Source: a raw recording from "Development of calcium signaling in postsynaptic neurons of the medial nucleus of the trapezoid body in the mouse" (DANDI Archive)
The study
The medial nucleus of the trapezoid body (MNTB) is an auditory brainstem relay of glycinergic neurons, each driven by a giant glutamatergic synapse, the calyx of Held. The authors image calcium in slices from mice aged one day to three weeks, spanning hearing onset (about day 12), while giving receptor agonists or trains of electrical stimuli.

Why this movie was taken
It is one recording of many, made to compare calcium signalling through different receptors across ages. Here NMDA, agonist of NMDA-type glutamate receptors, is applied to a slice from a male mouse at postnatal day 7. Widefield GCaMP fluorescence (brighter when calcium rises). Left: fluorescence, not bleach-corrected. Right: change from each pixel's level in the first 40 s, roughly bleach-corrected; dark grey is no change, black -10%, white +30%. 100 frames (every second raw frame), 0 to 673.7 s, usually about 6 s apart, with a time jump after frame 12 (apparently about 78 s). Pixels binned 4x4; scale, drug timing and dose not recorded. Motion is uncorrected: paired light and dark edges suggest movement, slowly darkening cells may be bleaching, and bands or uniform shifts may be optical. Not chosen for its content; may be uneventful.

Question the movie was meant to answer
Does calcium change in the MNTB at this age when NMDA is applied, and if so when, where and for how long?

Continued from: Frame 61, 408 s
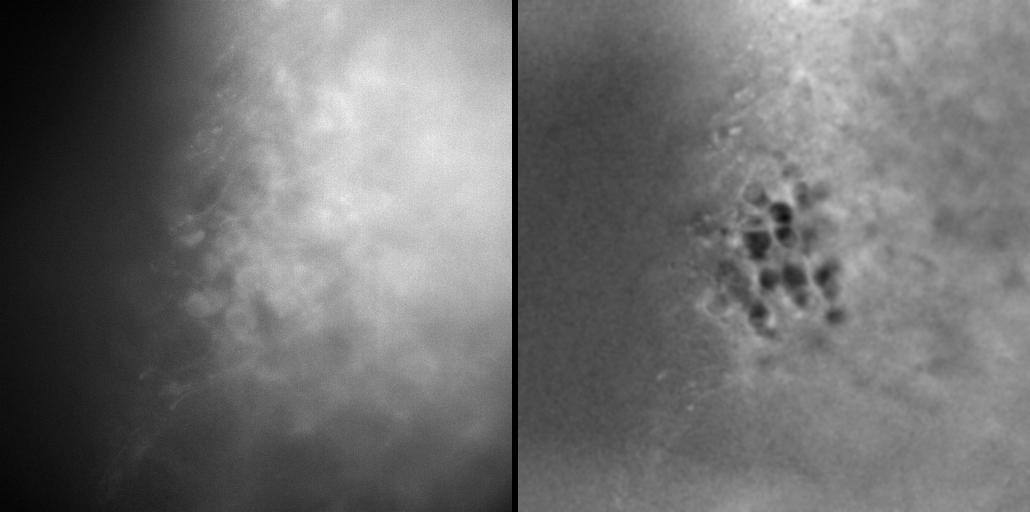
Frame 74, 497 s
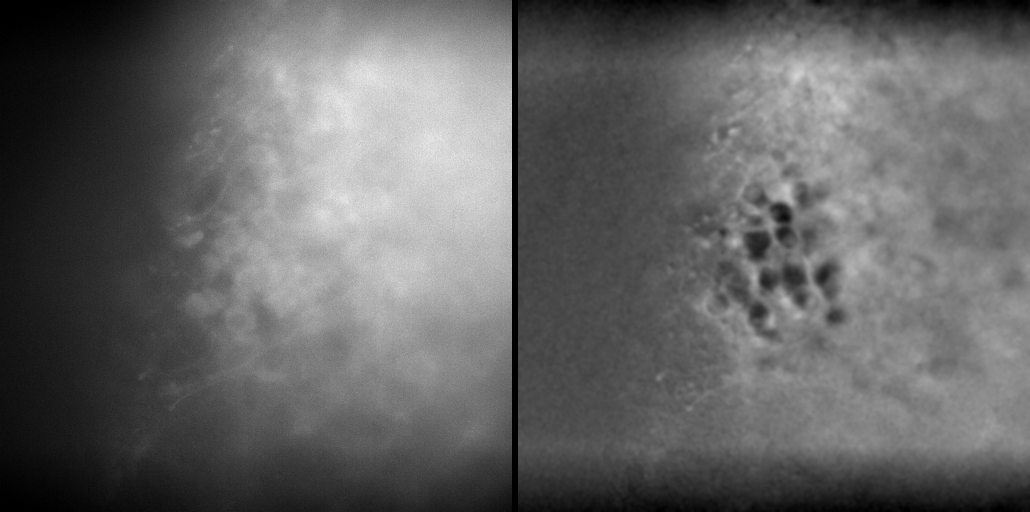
The neurons show no new calcium response and no recovery over these 89 s. About ten clustered somata sink a little further, by somewhat less than 1%, and grow darker against their surroundings, both in the full field and between the shadows. Their signal has been falling for more than four and a half minutes without a turn, which makes a prompt rebound from swelling less likely, although agonist may still be present.

The cells are also moving. The cluster and the soma at its cell-free edge creep by about one-twentieth of a soma width, and the beads and processes along the margin show stronger light and dark pairing. Broad, blurred patches in the deeper tissue stand out a little more from their surroundings, including in the full field at 483 s, so the shadows alone do not explain it. A compact pale patch above the stacked pair slowly brightens while its neighbours dim. Together these suggest continuing tissue movement or a creeping focal shift, probably with uneven bleaching, rather than calcium entry.

The general elevation of the deeper tissue declines slightly and remains well above zero.

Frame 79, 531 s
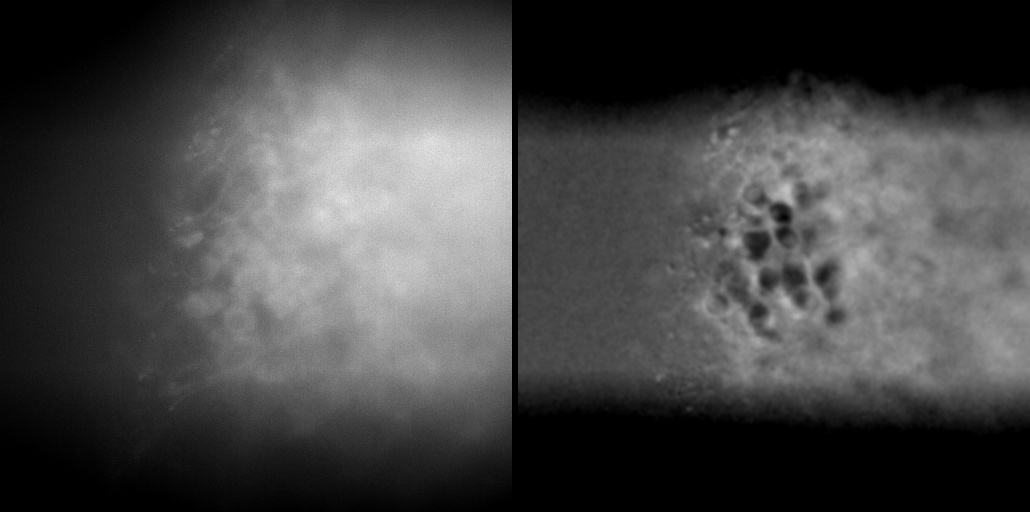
The neurons show no new calcium response and no recovery over these 34 s. From 504 to 524 s, in almost unchanged full-field light, about ten clustered somata keep their lopsided shading and their darkness against the surroundings, and no paler neighbour joins them. No soma brightens on its own across these four steady views, which is the clearest evidence in this stretch against renewed NMDA-driven calcium entry, although transients shorter than the sampling could be missed.

The blurred patches and thin curved process in the deeper tissue also keep their contrast. The tissue still creeps in the same direction, but so slowly that its movement over 20 s is barely detectable.

At 531 s deep shadow covers the tissue above and below the cluster, while the somata in the lit strip keep their pattern. The blackening is optical and says nothing about calcium in the hidden cells.

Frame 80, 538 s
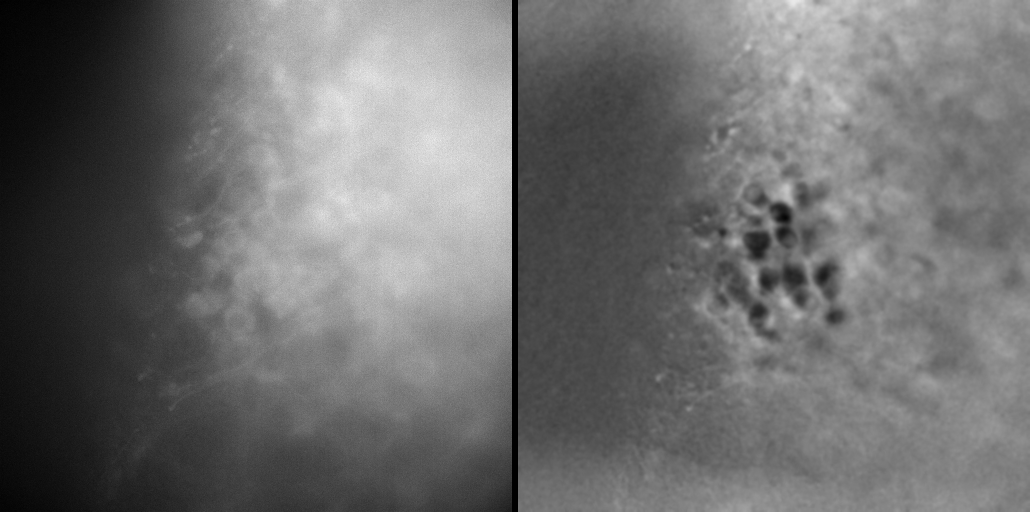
The neurons show no new calcium response and no recovery over these 7 s. About ten clustered somata keep their lopsided shading and stay darker than their surroundings as the shadow lifts, and the faintly darkened cells just above them stay faint. About eight of the ten now lie below their own starting fluorescence. A loss this indifferent to lighting still fits a lasting change in cell volume, focal position or indicator content better than calcium in motion.

The tissue above and below the cluster returns to view with no bright soma, so nothing suggests a sustained response developed there while hidden. The soma above the cluster is now only a small dark spot with a light edge, more likely displacement or defocus than calcium.

The deeper tissue looks darker once the black bands go, but its level is the same. It keeps an elevation of about 8 to 14%, with no sign of calcium being cleared or renewed over this step. Its blurred patches and thin curved process show no fresh movement.

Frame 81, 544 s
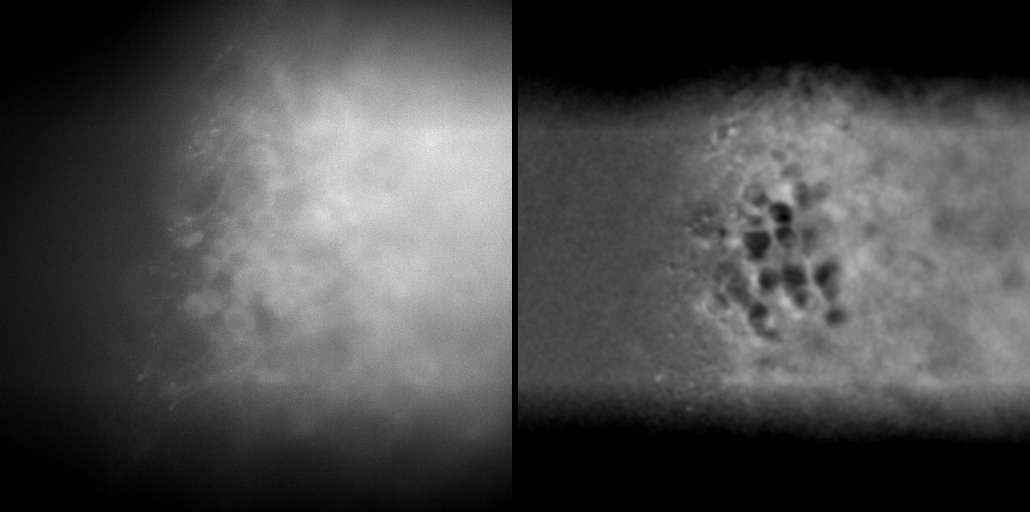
The neurons show no new calcium response and no recovery over these 6 s. About ten clustered somata stay equally dark against their surroundings, and the stacked pair keeps its uneven shading, with the pale crescent still on the same side of the lower cell. A brisk calcium change within these cells would be expected to alter their contrast with their neighbours, and it has not. So brief a step cannot reveal the slower decline these cells have shown, which still fits a gradual change in cell volume, focal position or indicator content.

The small dark spot with a light edge above the cluster stays in view near the shadow's margin, so no new response appears there. Deep shadow now hides the tissue farther above and below. That loss is optical, and calcium there cannot be judged. In the lit strip, the deeper tissue keeps its modest elevation, with no sign of renewed NMDA-driven entry.

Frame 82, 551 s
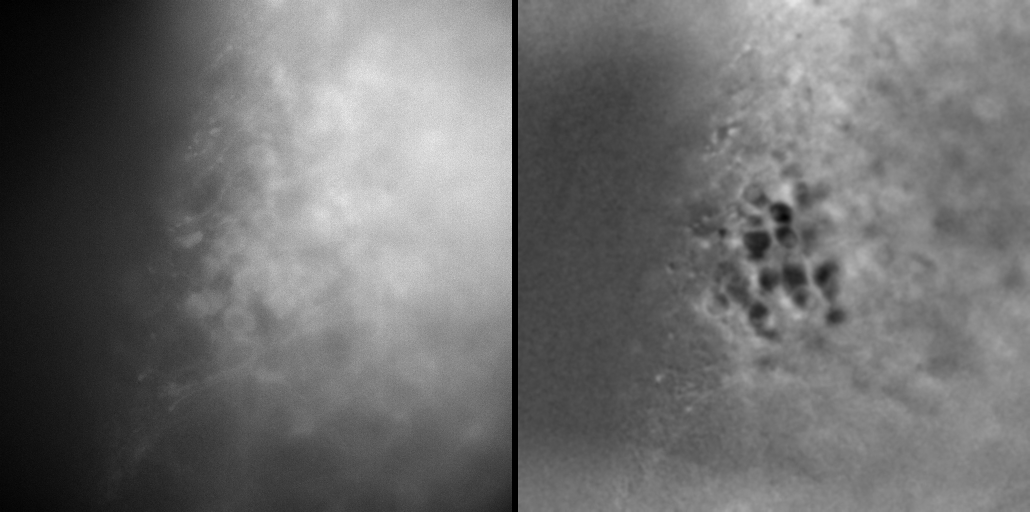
The neurons show no new calcium response and no recovery over these 7 s. About ten clustered somata keep their lopsided shading and stay darker than their surroundings as the shadow lifts. A few ring-shaped somata remain visible in the raw fluorescence near the cluster, so at least these cells still hold indicator. This fits the change in volume, focal position or indicator content already proposed, without saying which.

The tissue hidden above and below the cluster returns with no compact bright soma, so no strong, sustained calcium rise is evident there. Its blurred pale and dark patches are probably deeper, out-of-focus cells, and the small soma above the cluster keeps its dark spot.

The deeper tissue beyond the cluster and the nearly cell-free side both hold their levels as the bands clear. The deeper tissue therefore keeps its slowly fading elevation, and nothing shows calcium entering again.

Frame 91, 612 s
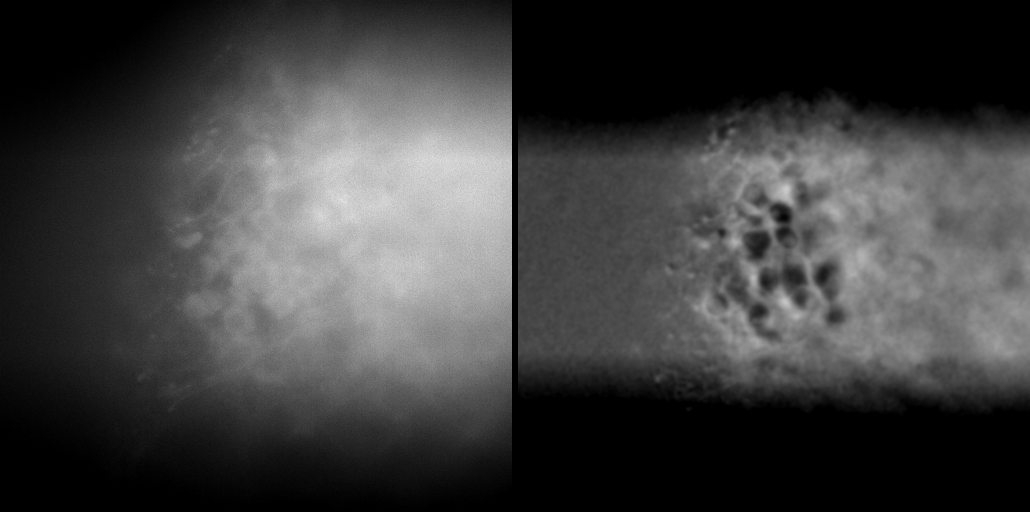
The neurons show no new calcium response and no recovery over these 61 s. In closely matched full-field light at 551, 558, 572 and 599 s, about ten clustered somata remain darker than their surroundings and sink slightly further. Their outlines in the change map stay put because they mark where the cells began; in the fluorescence view the cells themselves keep creeping and blurring. If they swelled or lost indicator, they are not visibly restoring volume or signal.

A compact pale patch just above the stacked pair stays near 20% above its early level in these views, wedged against darkened somata. Sustained calcium in a cell or process there is possible, but such a light and dark pairing more likely reflects a cell displaced into what was a darker gap.

The blurred patches and thin curved process in the deeper tissue keep their contrast, and the tissue keeps a reduced but clear elevation. By 612 s deep shadow hides tissue above and below the cluster, so calcium there cannot be judged.

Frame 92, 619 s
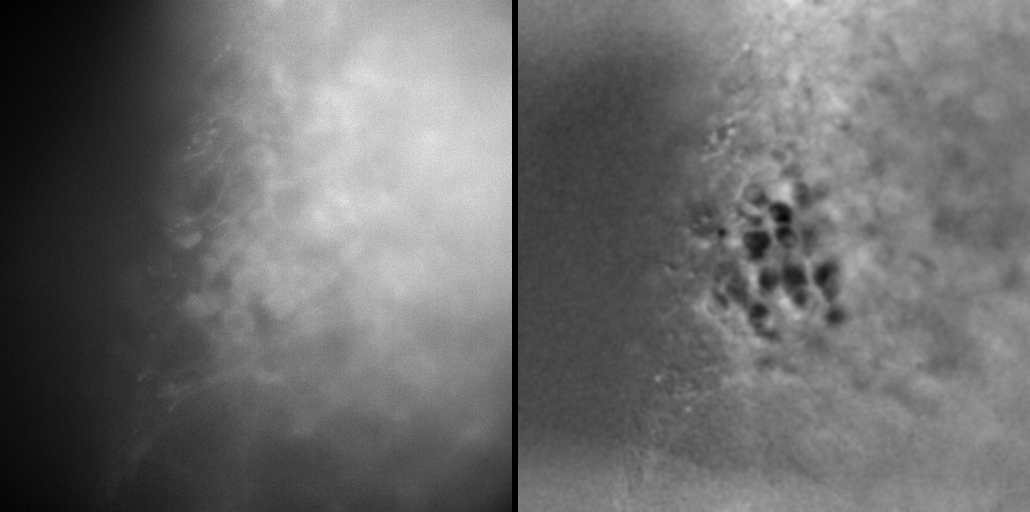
The neurons show no new calcium response and no recovery over these 7 s. About ten clustered somata keep their lopsided shading and their darkness against the surroundings as the shadow lifts, and nearly all of them now lie below their own starting fluorescence. The compact pale patch above the stacked pair stays beside its dark neighbour at the same level. Such a brief hold cannot exclude sustained calcium there, but the close pairing of light and dark still favours displacement or defocus.

The tissue hidden above and below the cluster returns without a compact, strongly bright soma, so no large lasting response is evident there, although a brief one could have been missed. One broad, round pale patch in the deeper tissue, well above the curved process, is probably an out-of-focus cell or group of cells. Its elevation, about 11%, could include residual calcium, but it was in shadow at 612 s and cannot be called a new rise. The lightening toward the upper edge has been there since the broad rise and is uneven in shading, so its calcium content is uncertain.

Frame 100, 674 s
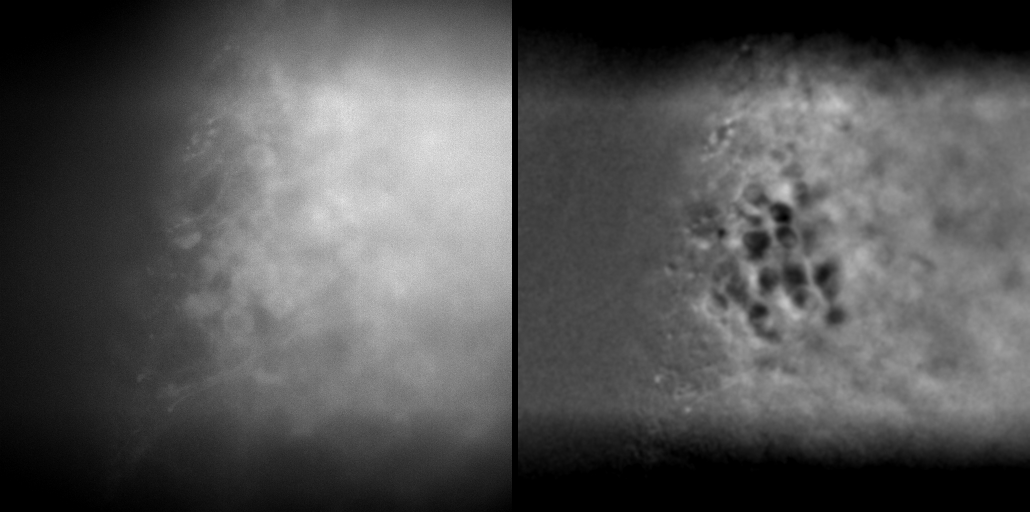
The neurons end the recording with no new calcium response and no recovery over these 55 s. In matching full-field light at 619 and 653 s, about ten clustered somata remain darker than their surroundings, and nearly all lie below their starting fluorescence, mostly by about 1 to 6%. They are still sinking, blurring and creeping sideways very slowly, so any swelling, focal shift or indicator loss has neither reversed nor fully stopped.

The round pale patch in the deeper tissue returns nearly unchanged when the shadow lifts. It is therefore a lasting offset, from residual calcium, displacement or defocus, rather than a fresh rise.

Overall, the candidate NMDA response is the broad, uneven brightening seen by 82 s. It faded fastest in the first minute or so and then slowly; about half of it remains in the deeper tissue at the end. It would fit calcium entry through NMDA receptors and recruited calcium channels at P7, followed by incomplete clearance or continued entry. However, it appeared across a gap in recording, with no recorded drug time and with tissue movement, so its onset, peak and cause remain uncertain.

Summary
MNTB neurons are normally excited by glutamate from one calyx of Held each. Bath NMDA bypasses the calyx and can load them with calcium through NMDA receptors and, after depolarization, voltage-gated calcium channels; pumps and exchangers then clear it. At first, about fifteen to twenty compact somata, probably principal neurons, were steady, except one edge soma facing the deeper tissue, which brightened by about 9% from about 34 to 75 s. By 82 s, after an unrecorded gap of about 78 s, the deeper tissue was about 18 to 25% brighter and several separate somata had brightened, probably from NMDA-driven calcium entry. The deeper tissue lost about a quarter of this rise by 170 s and about half by 674 s. Meanwhile about ten clustered somata brightened least, then sank slowly below their early fluorescence one after another, blurring and creeping sideways to the end, with no recovery or second response. Swelling with indicator dilution, a focal shift or indicator loss explains this better than calcium falling far below rest. Moving shadows hid parts of the field but left the lit cells' levels unchanged.

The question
Probably yes. Broad brightening of deeper tissue and scattered somata is present at 82 s, absent through 75 s; its onset and peak may lie in the gap. It fades fastest in the first minute or so, but the deeper tissue is still about 9% above its start at 674 s, against about 1% on the nearly cell-free side. This remainder may be calcium, or partly scattered light from shifted cells. Single cells differ: one isolated soma stood out no more than before the rise by about 204 s, and a compact cell above the cluster by about 354 s. The densely clustered neurons are largely unreadable because they blur and move. In a recording of the same field with the mGluR agonist DHPG, the deeper tissue showed no comparable rise and the somata stayed sharp for about ten minutes, so bleaching alone is unlikely. Two other P7 slices given NMDA also brightened broadly, then their somata dimmed and blurred. This supports NMDA as the cause, but without drug timing or a receptor blocker it is not proven.

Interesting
1. Several somata were bright and filled at 0 s, but later the cluster shows mainly broad, dim rings with darker centres. The cells may have swollen, lost indicator or left focus, revealing other cells. Filled cells in neonatal slices can be injured, calcium-loaded neurons (PMC11232372), which might make these more vulnerable. The change is clear, its cause is not. Repeating the test with z-stacks, a calcium-insensitive red fill and a membrane-integrity dye would separate these.

2. One edge soma brightened before the broad rise, then became a dim ring. It could have been spontaneously active, injured or reached first by NMDA. I am confident of the early rise, and unsure of its cause. Longer baselines, logged drug arrival and an NMDA-receptor blocker would test this.

3. Beaded processes along the cluster's margin sharpened by 170 s and persisted. In developing cortex and hippocampus NMDA causes lasting dendritic beading (PMC12502544), but these beads could be pre-existing varicosities brought into focus, which I think likelier. Two-photon stacks before and after NMDA, with and without a blocker, would decide.

